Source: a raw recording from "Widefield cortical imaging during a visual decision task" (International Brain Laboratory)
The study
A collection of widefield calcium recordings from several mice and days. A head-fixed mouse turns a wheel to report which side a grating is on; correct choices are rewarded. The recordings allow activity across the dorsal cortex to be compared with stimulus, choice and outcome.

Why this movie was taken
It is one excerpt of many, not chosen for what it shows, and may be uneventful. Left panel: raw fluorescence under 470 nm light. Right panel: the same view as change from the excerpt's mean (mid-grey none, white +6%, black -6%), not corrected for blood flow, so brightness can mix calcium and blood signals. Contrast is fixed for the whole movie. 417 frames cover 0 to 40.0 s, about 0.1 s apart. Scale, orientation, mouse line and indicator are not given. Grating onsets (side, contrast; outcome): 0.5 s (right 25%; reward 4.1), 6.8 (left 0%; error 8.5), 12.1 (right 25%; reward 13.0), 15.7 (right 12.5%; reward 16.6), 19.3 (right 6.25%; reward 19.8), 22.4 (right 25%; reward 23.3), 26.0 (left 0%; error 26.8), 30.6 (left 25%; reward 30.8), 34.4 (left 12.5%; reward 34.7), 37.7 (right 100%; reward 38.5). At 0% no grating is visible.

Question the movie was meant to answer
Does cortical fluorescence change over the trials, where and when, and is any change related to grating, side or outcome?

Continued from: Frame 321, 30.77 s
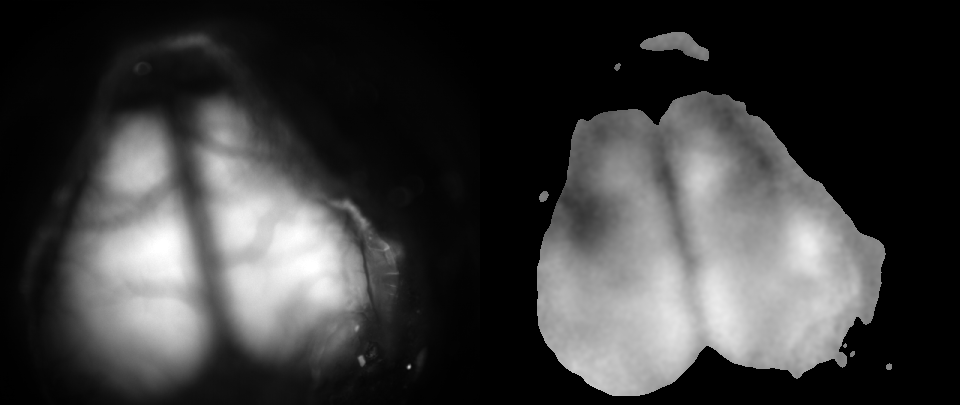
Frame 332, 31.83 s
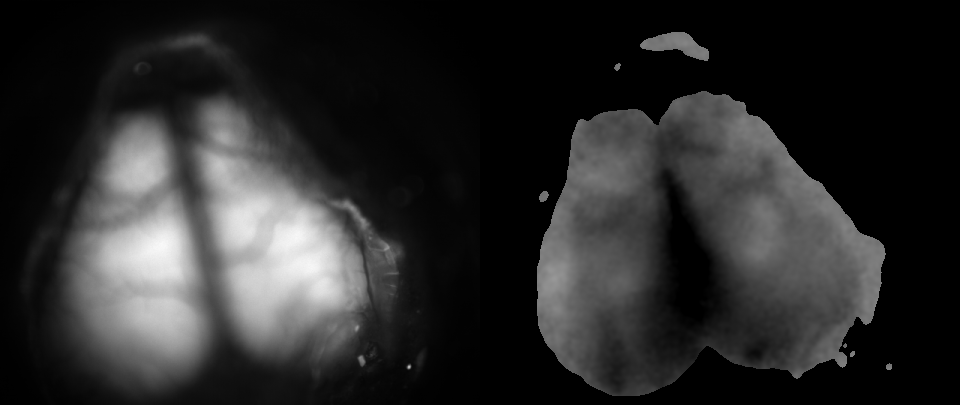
Retrosplenial cortex goes from a bilateral peak to a deep trough within a second of the choice. At 30.96 s, 0.16 s after reward, it nears saturation on both sides while the lagging sensorimotor trough mostly fills. Wheel turning or arousal probably drives this, since the rise began before reward. The compact lateral patch stands out less at 30.96 s and is fading by 31.15 s with the rest of cortex, so it shows no separate time course that would mark a grating response.

At 31.15 s the bright spot beside the sinus continues into a curved side branch, confirming a venous junction there. Paired mid-cortical areas, perhaps parietal or limb somatosensory, remain raised at 31.35 s and fade gradually through 31.63 s, as decaying calcium would. Anterolateral cortex does not saturate as it did after earlier rewards, so that lateral phase is not obligatory.

By 31.83 s a midline wedge much wider than the sinus reaches -6%, and posterior cortex dims. Reduced retrosplenial firing and more venous blood could both contribute. The wedge spreads within 0.2 s, too fast for arterial inflow alone, while the non-cortical rim stays steady, so changing light is not the cause.

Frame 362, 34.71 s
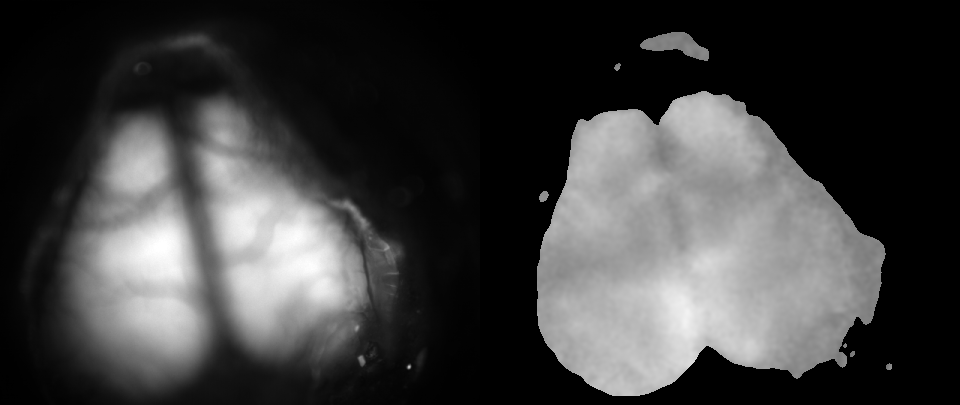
Sensorimotor cortex sinks into another pre-grating quiet phase, then most of the dorsal cortex rises together around the left 12.5% grating at 34.4 s. The midline wedge has largely refilled by 32.31 s but returns, broader, at 33.08 s, when retrosplenial cortex reaches about -7% for only a few tenths of a second. From 33.27 to 34.23 s the sinus and its junction are mostly very dark while frontal and anterolateral areas are lowered, and posterior tissue beside the vein is mostly closer to its mean. This more lasting, vein-shaped darkening, 2–3 s after the previous activation, suits venous blood, whereas the brief wedges must include something faster. The sensorimotor trough again fits holding still.

Retrosplenial cortex is recovering by 34.33 s, just before the grating, and frontal cortex climbs after it. By 34.71 s both hemispheres are well raised, most strongly in posterior medial, probably retrosplenial, cortex. The anterior sinus remains slightly darker than its flanks, so as at 30.77 s tissue activity probably contributes. Reward came only 0.01 s earlier and cannot be the cause; wheel turning, arousal or the grating could be. A posterolateral patch in one hemisphere was relatively bright before onset but no longer stands out, so no focal visual response is evident.

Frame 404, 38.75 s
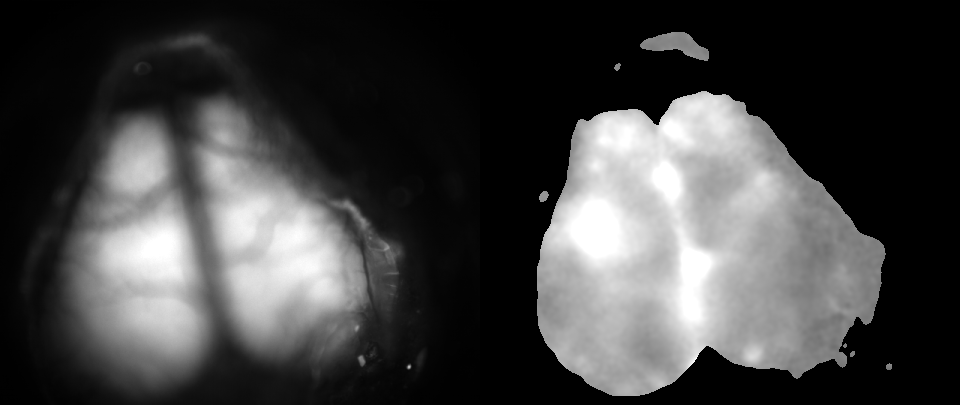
Mid-cortex produces the clearest paired activation so far, between trials rather than after a grating. First, frontal and medial cortex and the sinus surge at 34.9 s, 0.2 s after reward. Lateral bands in both hemispheres remain bright at 35.38 s while medial frontal cortex dips, perhaps with licking or wheel movement. At 36.44–37.02 s two compact areas, probably limb or trunk somatosensory or parietal cortex, saturate on both sides, then fade through 37.40 s. The sinus stays darker than its flanks meanwhile, so local firing is likelier than a vascular surge; a postural or limb movement may drive it. Frontal and anterolateral cortex are low, so my pre-grating "quiet" does not cover all sensorimotor cortex here.

At 38.08 s, 0.38 s after the right 100% grating, the pair is gone and posterolateral cortex has climbed to about +3% in one hemisphere while its counterpart stays near its mean. If the view is not mirror-reversed, that is the hemisphere opposite the grating, so a visual response is possible. Sensorimotor cortex on the same side also leads, so wheel turning could explain the imbalance instead.

The sinus surges at 38.27 s and again at 38.65 s, just after reward, and is already falling at 38.75 s though still saturated. A one-sided patch, anterolateral to the earlier pair, also saturates and probably reflects forelimb or whisker activity.

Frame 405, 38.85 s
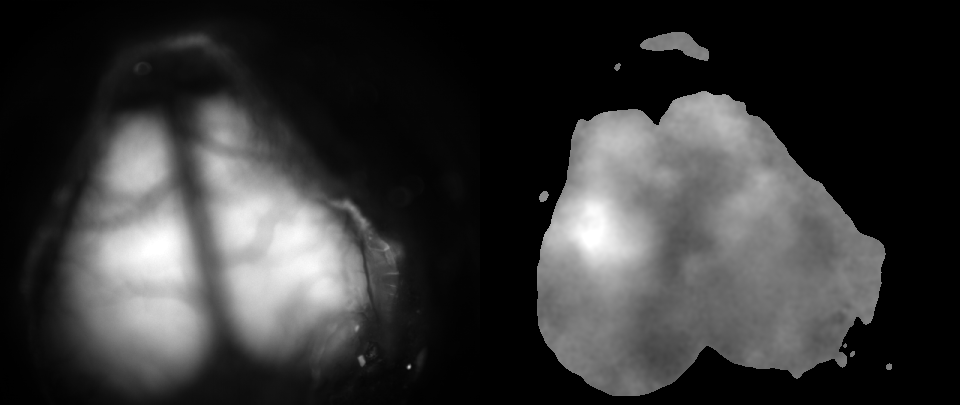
One sensorimotor patch stays active while the midline surge over it collapses, which separates the two signals more cleanly than the previous note could. In this frame the sinus falls by about 10% and retrosplenial tissue by 5–6%, bringing the sinus and its junction to around or slightly below the mean, and most cortex in both hemispheres drops by 1–3%. The surge had peaked at 38.65 s, so this is the steepest part of a fall lasting about 0.3 s. That is too fast for blood inflow and faster than many calcium indicators decay. A rapid change in venous absorption probably contributes, with medial tissue sharing the signal; the rim and vessel positions stay steady, so a lighting change or sideways brain shift is not the cause.

The patch keeps its place, with a smaller saturated core and a shoulder toward the midline, so local firing with calcium still elevated is the likeliest source. Its wider saturation at 38.75 s was probably inflated by the shared surge. The matching area opposite is only weakly raised, which fits one-sided forelimb or whisker engagement, perhaps during wheel turning or reward collection. Posterior visual cortex is near its mean 1.15 s after the 100% grating, with no focal visual response remaining.

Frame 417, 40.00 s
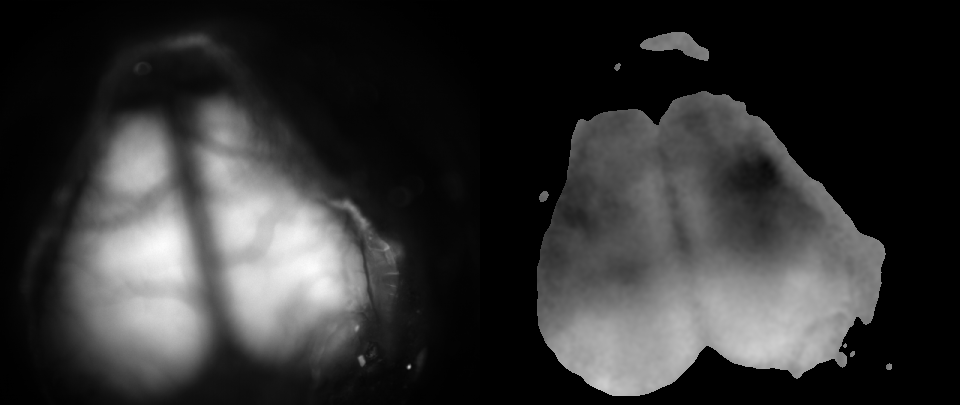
Sensorimotor cortex moves from one-sided activity into bilateral quiet, while posterior cortex ends raised. The patch fades gradually between 38.85 and 39.42 s, as decaying calcium would, while the sinus darkens. From 39.42 s a trough grows in the opposite anterolateral cortex; by 40.00 s both hemispheres are lowered, the formerly active one less deeply. Blood drawn in by the patch would predict the reverse, so reduced firing as the mouse settles is likelier.

At 39.62 s a midline wedge wider than the sinus reaches about -5%, then posterior cortex is above its mean by 39.81 s. Blood inflow alone cannot reverse that fast; rapid venous changes or a retrosplenial rebound could contribute. The posterior rise persists on both sides, 2.3 s after grating onset. Grating removal might contribute, but posterior cortex was similarly raised at 15.77 s, within 0.1 s of a grating and too early to be driven by it, so an arousal or anticipatory state is possible.

Across the excerpt, fluorescence follows probable movement and arousal more clearly than grating side or outcome.

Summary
Dorsal cortex pools calcium signals from many neurons, while blood absorbs light and adds shared changes; the non-cortical rim and vessel positions stay nearly constant, so unstable lighting and sideways brain movement matter little. At 0 s, before any grating, both hemispheres were broadly high, then fluctuated quickly. Frontal and medial cortex surged before the first reward (3.75 s) and again just after it (4.33 s), as around the first error (7.98, 8.65 s); anterolateral sensorimotor cortex outlasted them (5.00, 9.23 s). Sensorimotor cortex was low before seven of ten gratings, probably as the mouse held still, and higher around every outcome, probably with wheel movement or licking. Retrosplenial cortex dipped and recovered within tenths of a second (10.67, 25.10, 33.08 s), too fast for blood inflow alone. Paired mid-cortical areas activated between trials at 36.44–37.02 s. One sensorimotor patch stayed active at 38.85 s as a midline surge collapsed. By 40.00 s sensorimotor cortex was low on both sides and posterior cortex raised.

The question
Partly. Fluorescence clearly changes, mostly bilaterally, in sensorimotor, retrosplenial and posterior cortex. It relates more to trial phase, and probably movement or arousal, than to the grating: anterolateral cortex is raised at 7.69 s with no visible grating. In wheel-steering mice, movement likewise engages the whole dorsal cortex (PMC8324299). The best visual candidate follows the right 100% grating: at 38.08 s one hemisphere's posterolateral cortex is about +3% and the other near its mean, a left-right change larger than at 99% of moments here. It lies opposite the grating if the view is not mirrored, but sensorimotor cortex leads on that side too, so wheel turning could explain it. The lateral patch at 30.77 s was already climbing 1.2 s before its grating. Choice side is unresolved: one hemisphere's sensorimotor patch leads at 12.88, 19.90 and 38.75 s, all right-grating trials, but a second session of this mouse shows no consistent link. Outcome shows no consistent signature: reward and the first error had similar sequences, and the second error differed (28.17 s). Ten trials without blood correction or behavioural video cannot separate these causes.

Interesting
1. Posterior, probably visual, cortex is raised while parts of sensorimotor cortex are low at 15.77 and 40.00 s. This may be a quiet, visually attentive state, or a rebound after movement. It is an exception: the two regions usually rise and fall together here. Confidence is low for its meaning. Relate it to pupil size, wheel speed and choice accuracy across sessions, after blood correction.

2. Paired mid-cortical areas saturate at 36.44–37.02 s and then fade while the sinus stays darker than its flanks, between trials. Limb or trunk somatosensory cortex may be responding to a postural movement. I am fairly confident of local activity, less of its cause. Test with paw and body video, atlas registration and somatosensory mapping.

3. The sinus, its tributaries and medial cortex brighten abruptly together at 3.65, 19.90 and 38.65 s, then collapse within a few tenths of a second, while one sensorimotor patch persists at 38.85 s. Lighting and sideways shift are excluded. Rapid venous emptying with movement or strain, and medial activity showing around and through the veins, both remain possible; vessel-related changes of 10% or more occur in widefield fluorescence (PMC7647397). Compare a calcium-insensitive violet channel, breathing and licking.

